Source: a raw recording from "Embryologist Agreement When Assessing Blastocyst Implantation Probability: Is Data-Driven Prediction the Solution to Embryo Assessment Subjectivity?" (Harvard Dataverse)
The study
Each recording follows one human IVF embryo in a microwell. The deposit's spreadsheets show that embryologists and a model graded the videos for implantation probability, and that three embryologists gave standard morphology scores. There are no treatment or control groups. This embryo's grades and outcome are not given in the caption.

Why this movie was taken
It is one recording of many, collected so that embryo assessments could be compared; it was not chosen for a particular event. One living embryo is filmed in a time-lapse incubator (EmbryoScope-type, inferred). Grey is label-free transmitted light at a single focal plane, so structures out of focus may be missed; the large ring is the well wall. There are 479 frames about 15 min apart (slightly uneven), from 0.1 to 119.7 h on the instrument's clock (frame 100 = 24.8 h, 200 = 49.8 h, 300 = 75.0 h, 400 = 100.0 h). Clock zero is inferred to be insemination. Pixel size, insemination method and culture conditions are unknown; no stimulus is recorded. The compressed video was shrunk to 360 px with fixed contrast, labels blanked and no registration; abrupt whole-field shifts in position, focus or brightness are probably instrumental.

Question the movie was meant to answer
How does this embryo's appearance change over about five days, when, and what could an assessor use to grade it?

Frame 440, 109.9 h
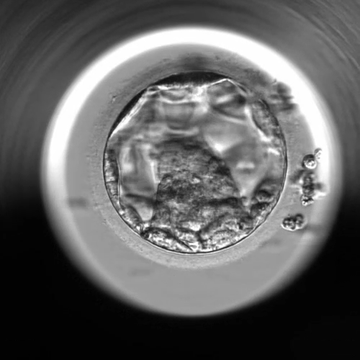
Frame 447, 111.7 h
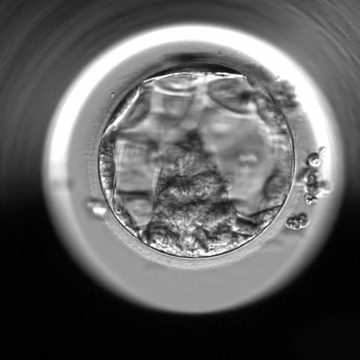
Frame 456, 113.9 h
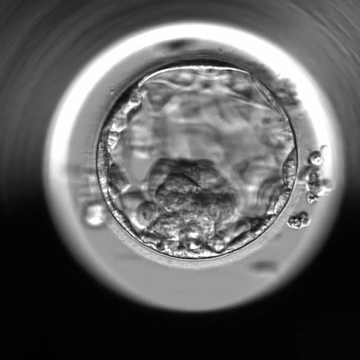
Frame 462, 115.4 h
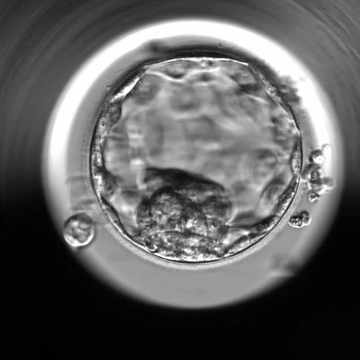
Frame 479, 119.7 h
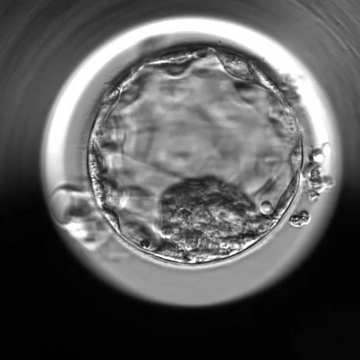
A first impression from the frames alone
Blastocyst material appears to leave through a narrow pre-existing zona track while the rest of the zona stays closed. Frames: a refractile body appears outside the zona at about 111.4 h, at the site of the paired line. It becomes a reshaping lobed group by 115.4-119.7 h, while the corona clump opposite hardly changes. The line darkened shortly beforehand, at 109.9-110.9 h (notes). Established: herniation or hatching through artificial zona openings is known. Inference: a hole made on day 0, probably by an injection needle, may stay mechanically weak for over four days and set the escape site. Caution: a blurred dark body also sits near this side in sampled frames from about 99 to 111.7 h, so loose debris or a displaced cell needs excluding.

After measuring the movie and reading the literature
Embryo leaks through old needle-like zona track
In one human embryo, a fine track across its shell, visible from the first hour, darkened on day five, and within about an hour and a half clear, blebbing material appeared outside at that same spot while the shell looked closed elsewhere in view; whether a sperm-injection needle made the track is not known.

Three things are missing: a focal stack to show material passing through the zona, a record of how the egg was fertilised, and a second embryo escaping at such a mark. The link rests on 1 escape in 1 of 4 embryos viewed.

A blastocyst must get out of its zona pellucida, and deliberate holes are known to influence where. Here a much finer mark was present before filming began. A paired line with an outer bead crosses the zona at lower left from the first frames. On the clear sector it ranks first in 7 of 7 usable averaged blocks and in 91 of 114 single raw frames, so averaging did not create it. Two blocks during compaction failed. The score itself is not distinctive: three other embryos give lines with similar score ratios. The full-thickness paired form is judged by eye.

The line then changes. In 5 of 5 frames from 441 (about 110.2 h) to 445 it is darker than any control angle. At frame 446 clear material appears outside at 151-155 degrees; the track's outer end is at about 156. It grows into changing lobes and spheres, which later spread over a wider arc. An earlier dark spell at frames 423-424 was not followed by escape and probably reflects drifting debris. That debris is visible elsewhere when the material emerges, so it is not the source. No other gap is seen in this focal plane.

The zona radius kept rising until frame 449, fell about 5% by 451, and recovered. A leak could explain this, but VBEF_1426 collapsed further without visible escape, so the fall is not evidence of one.

I conclude that embryo material probably left through the pre-existing track (0.85). That it is trophectoderm is untested. That a needle made the track is also untested (0.6): form and early presence fit, and the track lies about 75 degrees from probable polar bodies, near the usual right angle. Against this, one paper cites that injection holes close at once and are nearly undetectable after 15 minutes.

None of the three other movies shows escape or, in the block viewed, a comparable track. The record is silent and the paper was not available. The nearest opened result is small laser holes governing hatching in mouse embryos. What is left as new is one human case followed from a day-0 mark to the escape site. The test is to score such marks against escape sites in the remaining recordings, with focal stacks and insemination records.

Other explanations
1. Ordinary hatching coinciding with the track by chance: about 0.07. A hit within about 3 deg of one top-ranked line in 200 deg is roughly 3%, but other embryos also have lines with similar scores, so that figure leans on the track's appearance; the darkening beforehand is the stronger evidence.
2. Loose debris arriving there: about 0.02. The dark body is visible elsewhere at the same time, and the material grows from the zona surface.
3. A breach above or below the focal plane, with the in-focus line only a nearby crack or fold: about 0.06. Not excludable without the stack. The wide later spread (138-176 deg) could fit this or movement after exit.
4. As origin of the track: natural zona defect, a cumulus-cell process or other handling, together about 0.4 against ICSI. Other fine radial marks exist, including one near 184 deg.
5. As nature of the material: excluded fragments or dying cells rather than trophectoderm, about 0.25.

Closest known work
Nearest opened: PMC3606362 (passages). Mouse morulae given 10-micron laser holes hatch more often but more stay trapped; it cites that embryos with several openings prefer the largest. Same: a small pre-made opening governs escape. Left as new: one human embryo in which a fine mark already present at the start of filming, not known to be deliberate, is followed for over 100 h to the escape site and darkens before escape.
PMC1550249 (opened, passages): laser versus conventional ICSI; cites that the needle hole closes at once and is nearly undetectable at 15 min. Does not follow hatching in the passages read.
PMC11532623 (opened, passages): review; human zona ruptured at oocyte manipulation, one blastomere left after first cleavage. Same: day-0 injury sets later escape; differs: rupture, 2-cell stage.
PMC5760060 (opened, passages): human 8-shaped hatching at zona holes of 30 microns or less, with assisted hatching.
PMC8564066 (opened, passages): piezo 10-micron holes raise hatching in mice.
PMC12401136 (opened, passages): injection geometry. PMC8967278 (opened, passages): deliberate extrusion. PMC10310642 (opened, passages): cell debris left inside the zona.
PMC13025827, PMC7015891: abstracts only.

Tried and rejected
First line filter over all 360 deg with an off-centre circle: dominated by the corona clump, and the track did not stand out (range about -3.5 to 3.7 at 140-165 deg in frames 12-25 and 80-100). It tested strictly radial lines and the track is oblique; replaced by the tilted filter. Texture count outside the zona: contaminated by the well wall above about 160 deg, replaced by difference images, which also pick up zona movement and the wall near 172 and 195-206 deg. Filter run on the other movies: does not separate this embryo by score size. Line scores after frame 446 not read, because escaped material overlies the line. Radius fits after about 459 swing between centres and are not read as collapses. Projection: block medians and registration cannot have made the line, since it is also top in 91 of 114 raw frames, nor the darkening or escape, which are seen in raw frames; compression and downsizing are common to all angles. A single focal plane could still hide a second breach. Ten searches found no direct precedent in open PMC titles and abstracts.

